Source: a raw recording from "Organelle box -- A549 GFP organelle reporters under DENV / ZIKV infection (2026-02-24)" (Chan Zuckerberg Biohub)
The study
Live A549 human lung adenocarcinoma cells, each well carrying one GFP-tagged organelle marker, were imaged in 3D every 6 h on a spinning-disk confocal, in two uninfected wells, one with dengue virus and one with Zika virus.

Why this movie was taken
It is one field of many in a survey of organelle markers under infection, not chosen for what it shows. It comes from Zika well D3; other fields with this marker come from the same well, dengue well C3 and uninfected wells A3 and B3. Left, GFP-tagged VPS35 (retromer / endosomes), a maximum projection that may not span the cells' whole depth, shown with gamma 0.7; the brightest parts can saturate. Right, label-free phase, one plane. Both are grey, 0.352 µm per pixel. There are only 4 frames, at 0, 6, 12 and 18 h after the first; filming began a few hours after virus was added, dose not given. No channel reports which cells are infected. Contrast is fixed; bleaching, drift and focus are uncorrected. Cells can move, divide or detach unseen between frames. Fields of one well may overlap and are not independent replicates.

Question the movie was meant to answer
Does the amount or distribution of VPS35-GFP, or the shape or number of the cells, change over 18 h in a Zika-exposed well, and does any change differ from uninfected wells?

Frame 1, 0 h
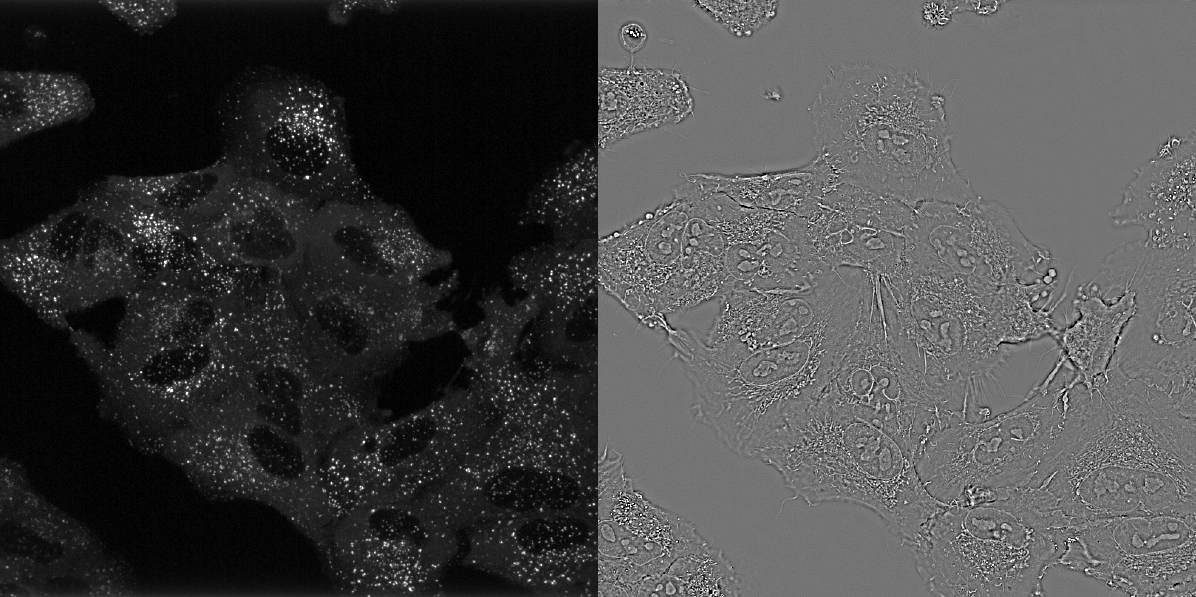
These A549 lung epithelial cells are sorting cargo through endosomes that carry retromer, whose core is VPS35, VPS26 and VPS29. In other work, Rab7 and SNX3 recruit this core from the cytosol to endosomes, where it rescues receptors and transporters from lysosomal degradation and sends them to the Golgi or the plasma membrane. VPS35-GFP shows both pools here: bright puncta, which are retromer-coated endosomes, and a dim cytosolic haze that largely spares the nuclei. Puncta lying over nuclei are probably endosomes above or below them, flattened by the projection.

Endosome arrangement already differs between cells. The cell at the island's upper tip and one near its left side gather endosomes beside the nucleus, probably by dynein transport toward the centrosome, while many neighbours scatter them through the cytoplasm. Most cells are flat and adherent, with intact nuclei and clear nucleoli in phase; one at the right margin of the island is shrunken and angular, apparently retracting.

Flaviviruses enter through endosomes and replicate on ER membranes, so infection could alter this traffic. Virus was added hours ago, but nothing marks infected cells, so this variation cannot be assigned to Zika. The frame is a within-field baseline, not an uninfected control.

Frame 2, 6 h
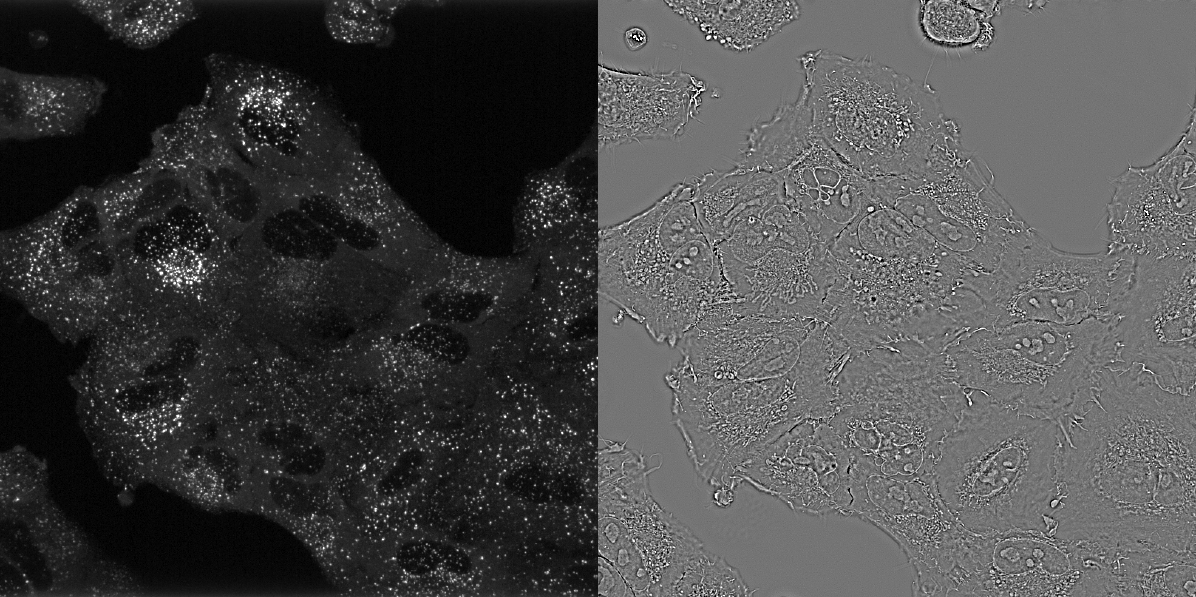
The epithelial sheet is spreading and has closed its two internal gaps while its retromer endosomes persist. Cell cover rises from about half to nearly two thirds of the field, although large cell-free areas remain outside the island. Cells now cover both the notch on the island's left side and the larger opening toward the right-hand cells, probably by lamellipodial crawling and new cell contacts; growth could contribute. The angular cell beside that opening is no longer recognisable, and flat cells occupy its place; it may have re-spread, divided or left.

Above the island, a cell cut by the edge of the field is rounded, with blebs at its side and thin fibres still holding the substrate. It could be entering or leaving mitosis, or detaching.

The tip cell keeps its perinuclear VPS35 cluster. A strong cluster at the left now lies on the opposite side of a nucleus; if this is the same cell, its centrosome and endosomes, or its nucleus, have probably repositioned. Central cells carry only fine, faint puncta, as some did before, which may reflect lower expression.

VPS35 shows no general loss or shift to cytosol: the density of puncta per cell area is unchanged. Rounding is limited to that one cell. This does not exclude infection, and nothing here can be assigned to Zika.

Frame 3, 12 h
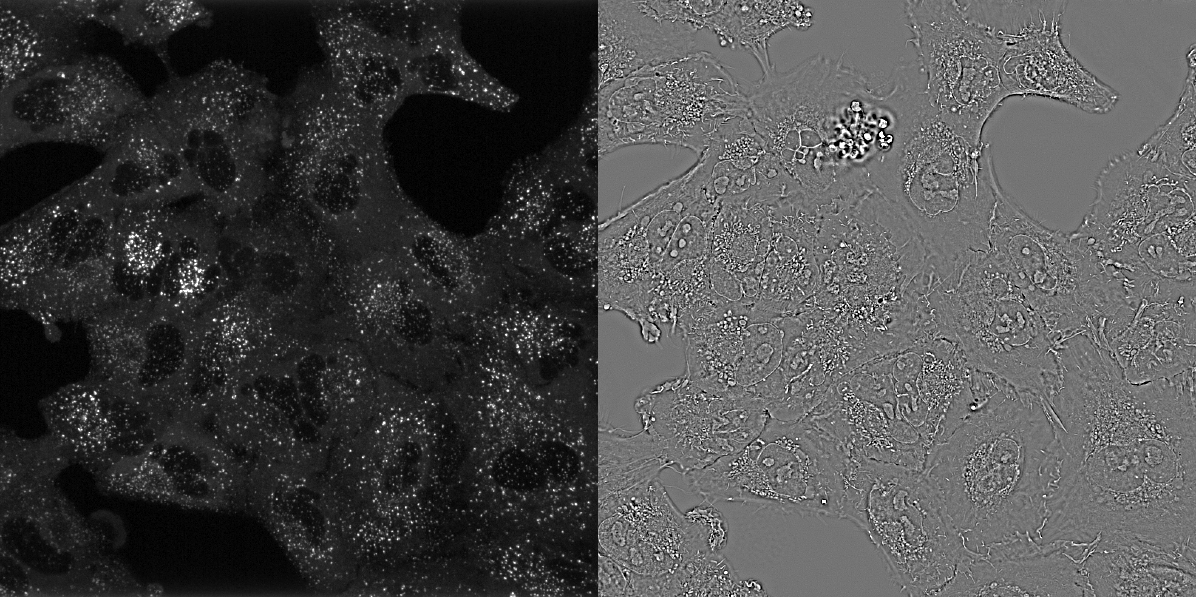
The island keeps spreading while at least one cell dies on or in it and many nuclei become lobed. Cells now join it to its upper neighbours, and two flat cells occupy the area near a rounded cell seen at 6 h, which may have divided or re-spread.

The tip cell's bright perinuclear retromer cluster is gone from the tip. Near its former position, phase shows a knot of refractile blebs about 24 µm across, resembling apoptotic fragments, with little VPS35-GFP. The cell that lay behind it, recognisable by its lobed nucleus, now sits beside the knot. The tip cell may have died and lost its GFP, but it could also have moved or dispersed its endosomes, and the fragments could come from another cell. Zika is a weak explanation: wild-type A549 cells resisted Zika-induced death for days at low dose through RIG-I and interferon [PMC7349056], and blebbing cells also occur in the uninfected wells.

The strong left cluster is now one of two beside adjacent nuclei. A high-expressing cell may have divided, although mitosis was not captured. Each cluster holds about three quarters of the earlier one's punctate signal rather than half, so a neighbour's endosomes gathering, or the tip cell moving in, is also possible.

Most nuclei were oval at 0 h, but many are now lobed or indented, and several curve around VPS35 puncta. Crowding, abnormal division or infection could cause this; uninfected wells contain such nuclei too. VPS35 stays punctate, with no sheet-wide loss.

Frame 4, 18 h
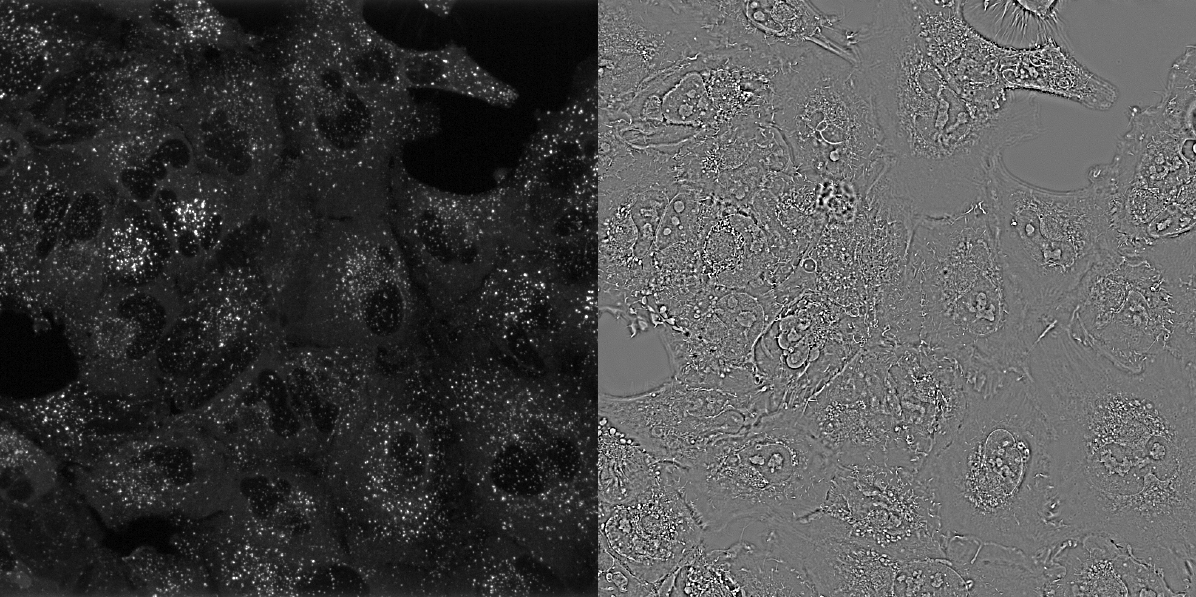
By 18 h the cells cover over four fifths of the field: they have closed the upper-left notch and most of the lower gap and narrowed the right-hand opening, while a gap at the left edge and the open area at the upper right remain. At the top edge, a cell partly outside the field has rounded up on radial retraction fibres, probably entering mitosis, although detachment is possible. The bleb knot is smaller and lies about 20 µm away, and intact flat cells lie around its former site; neighbours may be clearing the remains, or they may have drifted or dispersed.

Both strong VPS35 clusters persist, about 28 µm apart instead of 21 µm. This fits separate cells but does not prove division. One lies among the lobes of a nucleus, as at 12 h, and the other in the hollow of a crescent-shaped one. Below them, a nucleus that looked oval now curves around fine endosomal puncta. Lobed or indented nuclei are now the majority. In other work, Zika replication compartments assemble around the centrosome beside the nucleus [PMC13517270] and gather on one side of it in most infected A549 cells by 24 h [PMC13288479], a place where such hollows could form. Yet crescent and lobed nuclei with clustered endosomes also occur in the uninfected wells.

Across 18 h, retromer stays punctate: puncta per cell area fall by only about 8%, no more than in two of three uninfected fields. No Zika effect on VPS35 is apparent.

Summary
Retromer, built around VPS35, sorts cargo on endosomes, saving receptors and transporters from lysosomal degradation. In these A549 cells, VPS35-GFP marks endosomes as puncta above a dim cytosolic pool. Cells differ from the start in brightness and in whether endosomes cluster beside the nucleus or scatter.

At 0 h, a flat island of cells with mostly oval nuclei has open gaps. By 6 h, cells cover its left notch and right-hand opening, probably by spreading and crawling, perhaps with growth, and one cell at the top edge is rounded. By 12 h, the island joins its upper neighbours, and two flat cells occupy the area near that rounded cell. The tip cell's bright retromer cluster has disappeared from the tip, and an apoptosis-like knot of blebs lies near its former position. The strong left cluster is now one of two, beside adjacent nuclei. Many nuclei have become lobed or indented. By 18 h, cells cover over four fifths of the field, the blebs are smaller and displaced, both clusters persist, and a cell at the top edge has rounded up. Retromer remains punctate throughout.

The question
Largely answered for this field, only roughly for Zika against control. VPS35-GFP does not change in amount or pattern in a way that sets this field apart. From 0 to 18 h, puncta per cell area fall by about 8% and mean cell brightness by about 4%. In two other fields of the same Zika well, puncta fall by 9 and 18%; in three uninfected fields from two wells, by 4, 16 and 13%. Small declines therefore occur with or without virus, and bleaching or crowding may contribute. Losing a quarter of the puncta would have been detected. Distribution changes only in individual cells.

Cells cover about 50, 64, 74 and 82% of the field in successive frames, so their number there probably rises, but migration and division cannot be separated. Uninfected fields fill in similarly. At least one cell apparently dies by 12 h, and blebbing, dying cells also appear in uninfected wells. Nuclei become more lobed here, but lobed and crescent nuclei are also present in uninfected fields, and their frequency was judged only by eye. Infected cells are unmarked, and one well per virus cannot exclude a modest effect or one confined to a few infected cells.

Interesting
1. Strong retromer clustering may pass to daughter cells. One bright left cluster at 6 h becomes two at 12 h, and both persist at 18 h. Confidence is low: mitosis was not seen, each later cluster has about three quarters of the earlier one's punctate signal rather than half, and the tip cell's cluster vanishes in the same interval, so it may have moved in. Imaging every 10 min with a nuclear marker would test it; a centrosome marker would show whether the clusters sit there.

2. Nuclei lobe and curve around endosomes. Most nuclei are oval at 0 h; by 12 to 18 h many are lobed, and at least three wrap around VPS35 puncta. Zika replication compartments assemble around the centrosome beside the nucleus [PMC13517270], but a crowded centrosomal region, abnormal division or ordinary A549 lobing fits too, and uninfected fields contain similar nuclei. The shape change is fairly clear; a viral cause is very uncertain. Staining for dsRNA or NS3, lamin and γ-tubulin in infected and uninfected wells, with blinded counts, would separate these.

3. Neighbours may clear a dying cell. The bleb knot shrinks and shifts by about 20 µm from 12 to 18 h among intact cells. Airway epithelial cells can ingest apoptotic cells [PMC7448217], but engulfment here is a guess; drift or dispersal fits too. Faster 3D imaging with a caspase reporter and a pH-sensitive label on the dying cells, followed by viral antigen staining, would test clearance and whether the dying cell was infected.

